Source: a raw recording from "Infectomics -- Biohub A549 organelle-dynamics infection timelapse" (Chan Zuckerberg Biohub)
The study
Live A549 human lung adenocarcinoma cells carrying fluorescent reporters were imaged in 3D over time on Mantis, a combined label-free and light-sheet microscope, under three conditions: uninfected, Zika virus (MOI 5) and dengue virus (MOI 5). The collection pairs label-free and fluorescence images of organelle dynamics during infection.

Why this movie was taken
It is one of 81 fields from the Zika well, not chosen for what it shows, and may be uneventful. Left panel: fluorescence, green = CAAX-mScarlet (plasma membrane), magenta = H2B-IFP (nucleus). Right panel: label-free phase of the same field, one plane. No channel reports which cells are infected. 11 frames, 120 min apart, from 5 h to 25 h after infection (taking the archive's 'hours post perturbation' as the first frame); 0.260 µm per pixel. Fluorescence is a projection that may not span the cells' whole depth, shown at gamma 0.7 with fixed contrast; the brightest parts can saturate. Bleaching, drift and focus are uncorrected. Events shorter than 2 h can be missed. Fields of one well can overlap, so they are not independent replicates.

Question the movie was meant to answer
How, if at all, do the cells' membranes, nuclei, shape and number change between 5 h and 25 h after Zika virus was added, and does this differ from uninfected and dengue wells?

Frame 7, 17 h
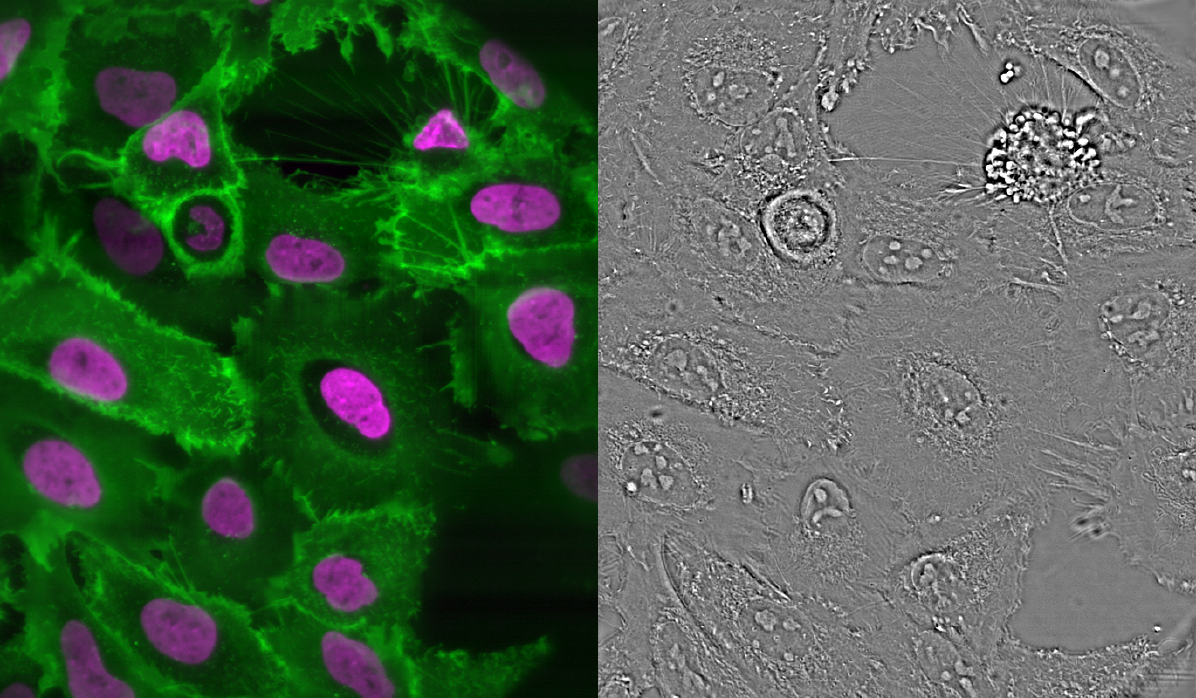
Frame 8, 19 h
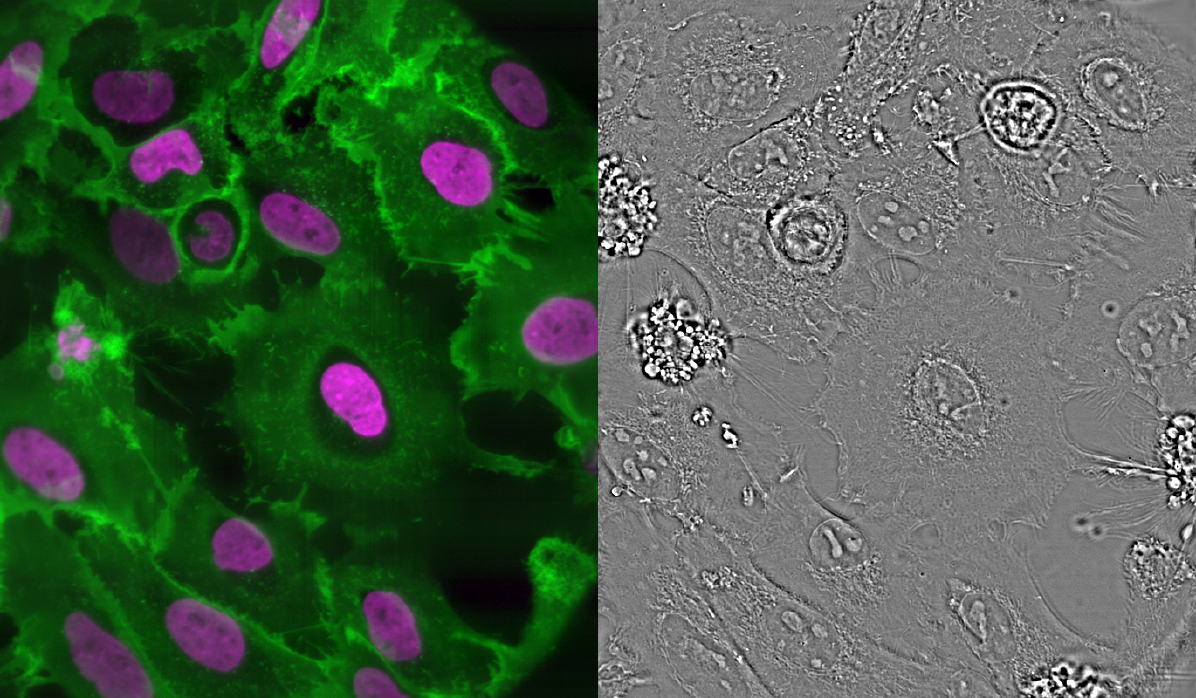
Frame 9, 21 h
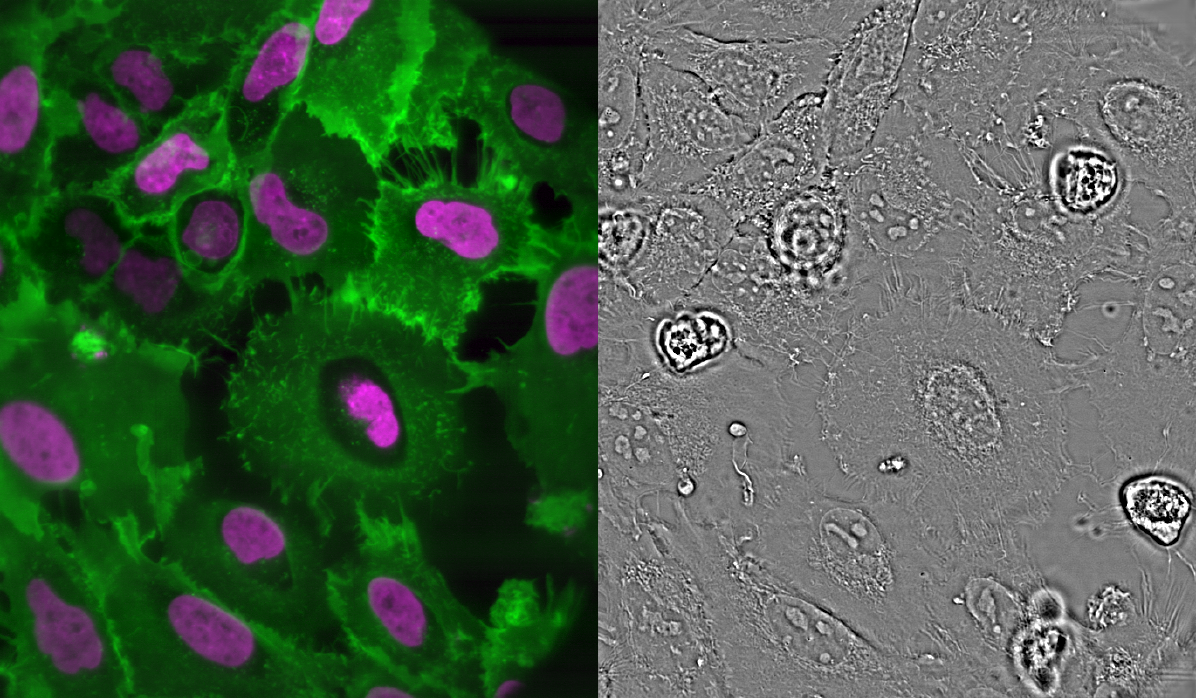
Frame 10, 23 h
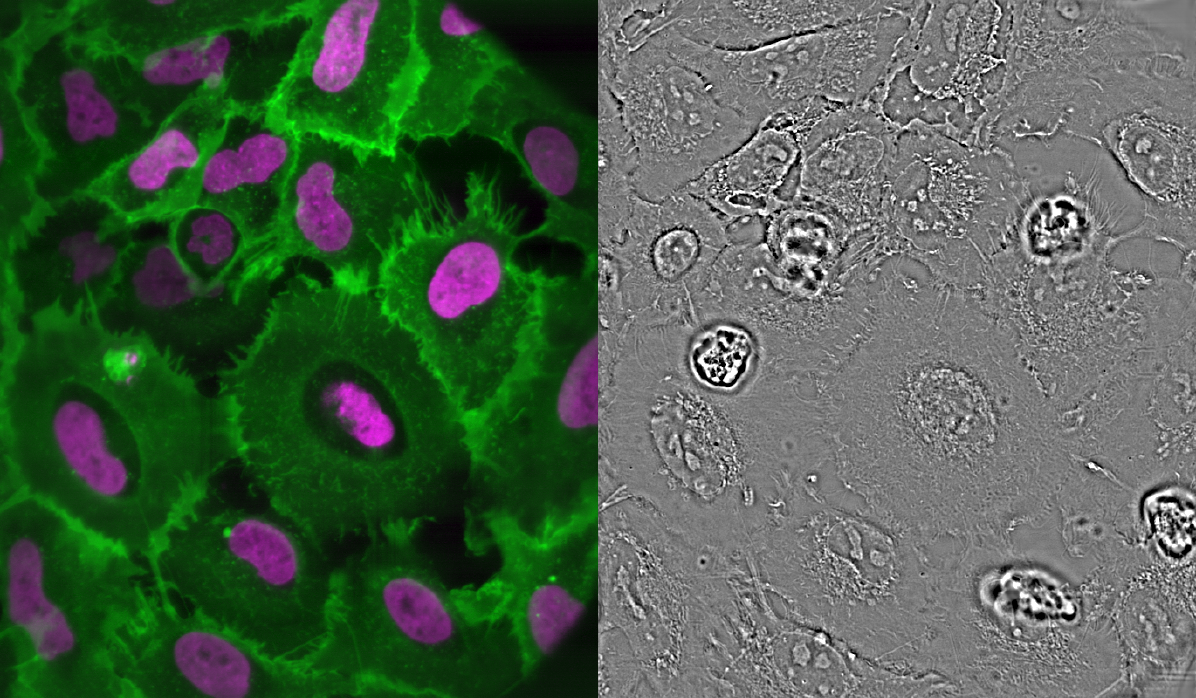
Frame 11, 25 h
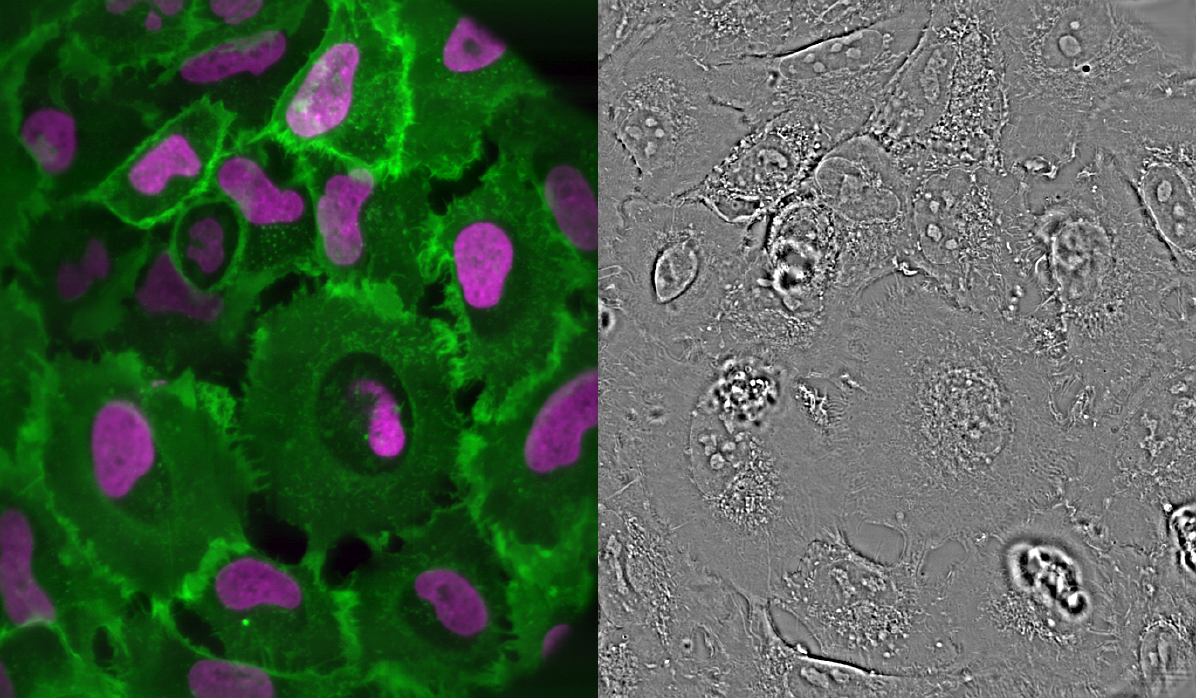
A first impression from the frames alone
A spread, non-dividing cell loses visible H2B from one pole of its nucleus over hours. Frames: the nucleus is smooth and complete at 19 h. One side is frayed at 21 h, and by 25 h H2B is a narrow comma with a faint tail at the rim of the CAAX-poor oval. The loss is polarised: the small constricted lobe visible at the other pole since early in the movie keeps a sharp edge and is the last chromatin to remain bright. Phase shows a granule-filled oval without clear nucleoli, and the cell stays flat without blebs. Established: Zika gathers ER-derived replication membranes on one side of the nucleus. Inference: a growing organelle mass could wedge under or beside one pole and tilt it out of the imaged slab, or the envelope could be failing at that pole. A soft, graded edge fits tilting through the edge of the slab. A ragged edge with chromatin strands would fit rupture. Neither mitosis nor rapid apoptosis fits four hours without rounding.

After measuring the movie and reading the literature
Nucleus partly hidden as organelles crowd one side
One side of a cell's nucleus fades from view over a few hours while granular organelles appear in its place; two uninfected cells did the same and one of them became whole again, so this is more likely a shifted or dented nucleus than lost DNA or a Zika effect, though depth was not tested.

The deciding test, a full-depth reslice, cannot be run on these files; nor can infection status or envelope integrity be checked. What follows about depth and cause is inference.

In one large flat cell of a Zika-exposed field the nucleus is smooth until 19 h, then one side of its H2B signal fades. By 25 h the bright part has fallen from 2974 to 1143 px and projected H2B by 56%, while other nuclei keep their mean brightness. The fade is real in the pixels. Its size alone is not exceptional: similar drops occur among tracked nuclei in general, including dying and mislinked ones. The soft, one-sided shape is what stands out.

Phase shows granules beside this nucleus from 11 h and across the faded area from 21 h. With the 19 h outline fitted to later frames, texture in the nuclear core rises from 27.8 to 32.3, and at 25 h is higher in the faded part (34.5) than in the retained part (30.5). The retained part rose too, so the match in place is modest. No H2B is visible in the cytoplasm.

The same sequence occurs without virus. Each of the two uninfected fields opened has one such cell. In B_2_003003 a soft notch forms at 17-25 h. In B_2_005002 projected H2B falls 45% by 19 h, then largely returns at 21 h in a round nucleus; two daughter-like nuclei follow by 23 h. That is one return in three cells, and approaching division may have helped it. It still shows that a large apparent loss need not be loss of chromatin, and that virus is not required. I found no clear case in two other Zika fields or one dengue field, but the search was mostly by eye and a few soft nuclei were not followed up, so rates are unknown.

The simplest account is a nucleus tilted or dented by its neighbouring organelles, about 75%. The projection, which may not span the cell's depth, could by itself produce the fade if one pole leaves the slab; a real dent would look similar. The first reader's tilt option is supported; the rupture option is disfavoured but not excluded; a link to Zika is unsupported.

The nearest paper opened reports vimentin in the concavity of dented cancer nuclei and vimentin-dependent dysmorphia in A549 (PMC11647624). Zika does gather membranes and cytoskeleton near the nucleus (PMC10754076; PMC10766649), so a contribution in this cell is possible. What remains new is the live sequence in three cells. Practical caution: in these projections one-sided loss of H2B should not be read as chromatin loss without z-stacks.

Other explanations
(1) A Zika replication compartment adding to the push in this cell: about 15%. For: timing after 19 h; published perinuclear ZIKV compartments; this cell is the most extreme of 3. Against: 2 uninfected cells do the same; granules already beside the nucleus at 11 h; 0 of 2 other Zika fields. Untested: no infection marker. (2) Envelope rupture or chromatin loss at one pole: about 7%. For: slightly ragged edge at 21-23 h; no return seen. Against: no H2B cloud or strands in the log-scaled image, and a similar fade reversed in 1 uninfected cell. Untested: no lamin, NLS or cGAS marker; out-of-slab chromatin would not show. (3) Bleaching, saturation or whole-field focus: about 2%; neighbours stay bright. (4) Mitosis or apoptosis: about 1%; cell flat throughout.

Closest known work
Nearest opened: PMC11647624: concave nuclei with vimentin gathered in the concavity in MDA-MB-231 cells; vimentin-dependent nuclear dysmorphia in TGF-beta-treated A549. Same: a one-sided dent next to perinuclear material, no virus, A549 included. Differs: fixed cells, vimentin. Left as new: only the live sequence in 3 cells and one return in 1 of 3. PMC7262599 (opened): centrosomes mostly lie beneath the flat nucleus in U2OS; no organelle mass or nuclear masking. PMC10754076 (opened passages): ZIKV replication compartments converge at the nucleus; passages seen do not report masking. PMC10766649 (opened passages): ZIKV gathers cytoskeleton around the nucleus by 24 h. PMC5915449 (opened passages): ZIKV perinuclear factories. PMC3344930 (actin cap) and PMC10120019 (lipid droplets deform nuclei): openings only.

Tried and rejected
Automated screen for soft partial nuclei: main 5/128, other2 (Zika) 13/107, other4 (Zika) 5/84, other6 (uninfected) 3/110, other7 (uninfected) 2/85, other9 (dengue) 0/50 nucleus-frames. It found main frames 10-11, other7 frame 11 and other6 frame 8 but missed main frame 9 and other7 frame 10; many hits were overlapping or dying nuclei, so no rates are claimed. The higher raw count in other2 was checked only in part: a crescent nucleus with sharp edges around a clear space was not counted as the same thing; a shallow dark spot was ambiguous; three soft-looking nuclei at frame 1 were not followed up, so the Zika count of 0 of 2 may be low. Linking nuclei frame to frame gave drops below 0.75 in every movie except as link errors or deaths could explain, which were not separated; total intensity alone is therefore not diagnostic.

